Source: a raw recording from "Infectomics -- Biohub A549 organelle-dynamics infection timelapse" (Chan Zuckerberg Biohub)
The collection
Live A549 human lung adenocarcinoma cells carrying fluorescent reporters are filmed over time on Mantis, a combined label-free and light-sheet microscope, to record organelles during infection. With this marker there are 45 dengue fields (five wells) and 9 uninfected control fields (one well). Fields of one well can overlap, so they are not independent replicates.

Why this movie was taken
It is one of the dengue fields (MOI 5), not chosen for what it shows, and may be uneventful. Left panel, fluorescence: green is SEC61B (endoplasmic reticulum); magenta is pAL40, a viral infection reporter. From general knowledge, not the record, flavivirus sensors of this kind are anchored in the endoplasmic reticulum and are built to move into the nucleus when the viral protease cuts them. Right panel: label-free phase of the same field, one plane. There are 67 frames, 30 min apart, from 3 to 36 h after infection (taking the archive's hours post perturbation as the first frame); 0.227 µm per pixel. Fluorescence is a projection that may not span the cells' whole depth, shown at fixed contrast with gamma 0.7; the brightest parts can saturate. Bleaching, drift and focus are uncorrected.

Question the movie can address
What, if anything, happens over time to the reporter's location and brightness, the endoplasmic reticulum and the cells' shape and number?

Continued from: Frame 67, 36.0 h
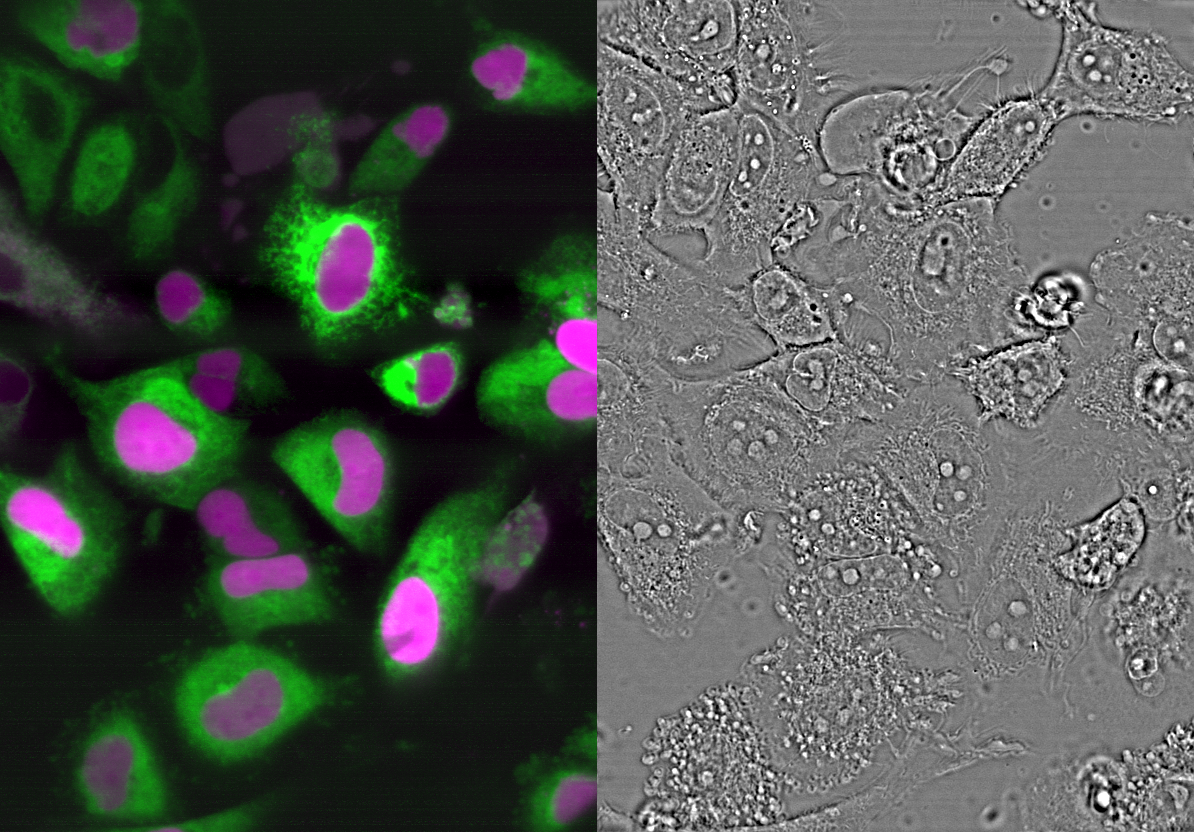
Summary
SEC61B marks the ER, where dengue translates and cleaves its polyprotein. pAL40 is probably tethered there until viral protease releases it for nuclear import. At 3 h, pAL40 was cytoplasmic and often punctate, and no nucleus was clearly enriched. One nucleus brightened from about 6 h and a second by 9.5 h; accumulation was common by 14 h and prominent in most reporter-bright cells by 18.5 h, though one puncta-bearing pair stayed comparatively dark and a few cells carried too little reporter to tell. Puncta faded as nuclei filled, but they fade as much in uninfected fields. Responders kept dividing through about 28 h: pAL40 dispersed when the nuclear envelope opened, then refilled daughter nuclei within about an hour. The ER stayed extended in most cells, but dense juxtanuclear masses formed beside indented nuclei, sometimes reversibly. From 29 h, at least eight responders died, some by shrinking and blebbing, others by ballooning, one after a bout of vacuolation, while many survivors remained spread with bright nuclei at 36 h.

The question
The movie largely answers this. pAL40 moves from cytoplasm to nucleus asynchronously (3, 11 and 18.5 h), with nuclear signal still strong at 29.5 h. Mean reporter signal over the field rose only about a quarter by 26.5 h while nuclear area rich in reporter rose many-fold, so redistribution dominates; saturation and cells crossing the edges limit the figure. A dengue field from another well shifted on the same schedule, whereas nuclei in three uninfected fields (one well) stayed dark to 36 h and no comparable run of deaths occurred there. Spontaneous cleavage and imaging stress are therefore unlikely as main causes. The ER rearranges locally, without general collapse except in dying cells. Cells round and respread at division, and several collapse or swell from 29 h. Division added cells early, but net number is uncertain. Infection of individual cells was not independently confirmed.

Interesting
1. Division reveals the cleaved pool. Responder daughters refill their nuclei, whereas the puncta-bearing pair stays dark after dividing by 17 h. That pair may lack active protease. I am confident in the contrast, less in its cause. Test with a cleavage-resistant reporter, a protease inhibitor, and staining for NS3 or double-stranded RNA.

2. Responder nuclei cup around dense ER (11, 18.5 and 29.5 h), and some later unfold. In other work, perinuclear ER signal grows with dengue infection [PMC9640912], so viral membranes may press on the nucleus. But one indentation preceded strong nuclear reporter, post-mitotic reassembly can look similar, and indented nuclei also occur in uninfected fields. The shape is clear, viral causation uncertain. Test with three-dimensional imaging of ER, lamin and centrosome, plus NS3 staining, in infected and control cells.

3. Nucleoli look irregular in many cells at 3 h but rounder and smoother in many at 29.5 h, whereas many in uninfected fields are still lobed or elongated at 28.5 h. That favours altered ribosomal RNA synthesis over culture age, but some control nucleoli are round, a dark-nucleus cell here seems to share the change, and shape was judged by eye. My confidence is low to moderate. Test with fibrillarin imaging and nascent RNA labelling, scored blind against controls.

